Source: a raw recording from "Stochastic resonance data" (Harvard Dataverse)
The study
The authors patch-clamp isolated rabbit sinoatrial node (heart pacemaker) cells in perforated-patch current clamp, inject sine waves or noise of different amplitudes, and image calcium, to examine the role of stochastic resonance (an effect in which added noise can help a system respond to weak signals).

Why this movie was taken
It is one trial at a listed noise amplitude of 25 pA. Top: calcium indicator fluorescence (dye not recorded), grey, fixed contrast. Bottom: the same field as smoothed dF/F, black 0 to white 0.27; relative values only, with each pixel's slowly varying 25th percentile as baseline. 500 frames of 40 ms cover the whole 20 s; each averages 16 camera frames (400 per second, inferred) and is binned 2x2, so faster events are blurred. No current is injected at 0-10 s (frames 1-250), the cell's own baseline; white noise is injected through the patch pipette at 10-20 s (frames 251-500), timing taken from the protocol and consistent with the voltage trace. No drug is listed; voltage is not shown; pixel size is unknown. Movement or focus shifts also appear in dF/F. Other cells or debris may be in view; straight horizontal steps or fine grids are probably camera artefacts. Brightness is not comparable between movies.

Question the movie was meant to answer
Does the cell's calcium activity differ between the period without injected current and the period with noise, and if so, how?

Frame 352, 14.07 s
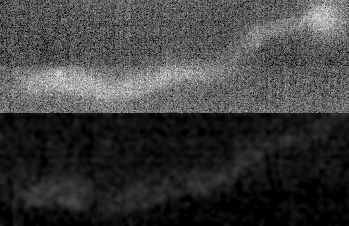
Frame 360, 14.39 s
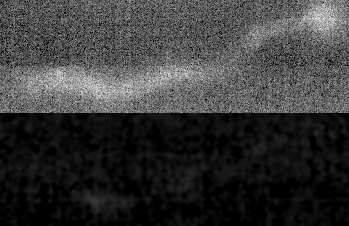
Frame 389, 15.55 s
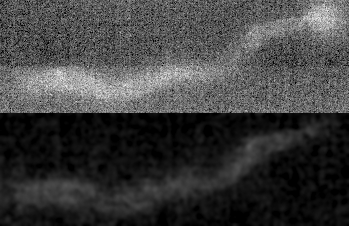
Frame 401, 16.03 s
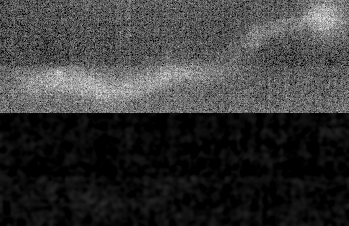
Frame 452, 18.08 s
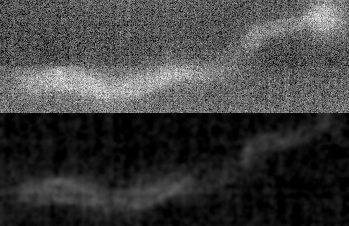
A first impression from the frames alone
A hidden calcium rhythm of roughly 1 s may continue between beats, so long intervals are skipped beats. Seen: after four noise-period beats, the first clear failed release comes at a similar delay from upstroke: 13.07-13.15 s after the 12.06 s beat, 15.07-15.11 s after 14.07 s, 16.47-16.55 s after 15.55 s, and 19.04-19.12 s after 18.08 s, each about 1 s. In the longest interval a second failure follows at 17.27-17.39 s, then the beat at 18.08 s, spaced by about 0.8 s. Late in the pause, broad events at 9.06, 9.98 and 10.7 s have similar spacing. Known: store refilling and ryanodine-receptor recovery set a calcium-clock period. Inference: the clock may run fairly regularly while the membrane follows only some cycles, so the irregular beating would be partly skipped cycles. Stochastic resonance would act on the chance of capture, not on clock period. The sample is small and the delays were noticed after the fact.

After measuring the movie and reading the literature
Beat intervals do not fit skipped one-second ticks
In one heart pacemaker cell, small failed calcium releases came about one second after four of five beats during injected noise under one counting rule, but the five beat intervals did not fit a steady one-second clock that sometimes skips a beat.

Two tests this idea needs could not be run: voltage alignment and a repeat on the same cell. What follows rests on one cell, nine beats and five listed failed releases.

A pacemaker cell's stores refill after each beat, and small calcium releases help start the next. The reader proposed a clock of about one second that keeps ticking when no beat follows. All five failed releases are visible; two are nearly cell-wide, three are local or weak. Under one prominence cut, first failures follow 4 of 5 complete noise-period beats by nearly the same delay, 1.00-1.04 s from upstroke. That favours the reader, and a dead time plus constant rate would rarely give it if unselected. But a similar-sized event at 18.64 s, 0.60 s after its beat, falls just below this cut; height cuts give at most 3 of 4; before noise the rule gives 0 of 3. In the pause only 2 of 5 intervals are near one second.

Skipped ticks should make beat intervals near whole multiples. The five noise-period intervals do not fit 1.0 s (p=0.71), nor any period searched (p=0.56). Simulation shows this test would usually catch a clock with jitter up to 0.15 s, but not one with 0.30 s. So a regular clock is disfavoured, not a loose one.

Another possible timer is the injected current. During noise, onsets match across recordings in 4 of 10 pairs; those 4 do not match before noise, and background pixels show no significant match. This suggests a reused noise waveform, which is inferred, not stated in the record. This cell's six beats fit the shared times (p=0.013). Against it, the five listed failures do not (p=0.40), quiet periods do not (p=0.14), 590 matched none during noise, and 590 matched 589 before noise. So current may time some beats; it is not shown to time the failures.

The economical account is recovery after each beat, then irregular release that sometimes fails. The cause is untested. Failed ignition with a longer release period is published for adenosine (PMC9730041), and variable beat-to-release delay in rabbit cells (PMC3695077). The source paper reports noise-amplified calcium and voltage, not this rhythm, in the text read.

Averaging to 40 ms cannot make a one-second period, but noise, baseline and cut decide which small releases count. In 606 before noise, six intervals lie near multiples of 0.64 s (p=0.035, uncorrected across sets), so the broader idea stays open.

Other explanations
1. Fairly regular ~1 s clock with skipped beats (the reader's): 10%. For: 4 of 5 noise cycles under one cut; constant-rate model gives P<0.005 if unselected; reader's event intervals fit 1.0 s at p=0.03, but p=0.16 after searching periods; 15.08 and 19.04 lack a shared counterpart. Against: beat intervals, 2 of 5 pause intervals, no 1.0 s autocorrelation peak under noise.
2. Post-beat recovery time with a fairly narrow first release at ~1 s, then reset, not a continuing rhythm: 15%. This is the known local-release period. For: the four delays. Against: 18.64 s, the empty 10.72 cycle, 0 of 3 before noise.
3. Injected current alone sets every failure time: 10%. For: beats and 17.24, 18.64, 14.72 have counterparts. Against: the five-failure test, and failures in the pause without noise.
4. Imaging noise, movement or processing: low for 17.28 and 19.04; open for 13.08, 14.76 and 18.64.

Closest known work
Nearest: PMC9730041 (opened, passages). Adenosine lengthens the local-release period, and an insufficient release ensemble gives a 'failed AP attempt' and arrhythmic firing. Same: failed diastolic releases in slow, irregular cells. Differs: adenosine, not noise; no hidden fixed period in the passages read.
PMC3695077 (opened, passages): single rabbit cells; the delay from transient peak to local release, averaged per cycle, predicts cycle length, with cycle-to-cycle variation. Differs: no skipped cycles.
PMC8063038 (opened, passages): guinea-pig; dormant cells lack rhythmic releases, ~1 Hz small potentials on awakening. Differs: no noise.
PMC13174630 (source, opened, parts). PMC4337365 (opened, passages): background review.
Left as new: only the untested skipped-tick idea, and possible same-noise timing across cells.

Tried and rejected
Height and prominence cuts, 13-segment detection, masked autocorrelation, integer-fit test with power, dead-time simulation, cross-cell matching with circular shifts, background-only control. Rejected: my first claim that no counting rule returns four ~1 s delays (a check does); the shared template as the cause of the five listed failures (p=0.40-0.63); 590 as confirmation (0 of 4 pairs); 573 (no usable signal). Searches for frozen-noise timing in pacemaker cells gave no direct match. Processing: the 40 ms averaging and 2x2 binning are too short to create a 1 s period, but may blur small releases, and possible temporal filtering by depositors is unknown. The rolling-baseline window is about 4 s; it can change small-event heights, so which events pass a cut, but no control for that was run.

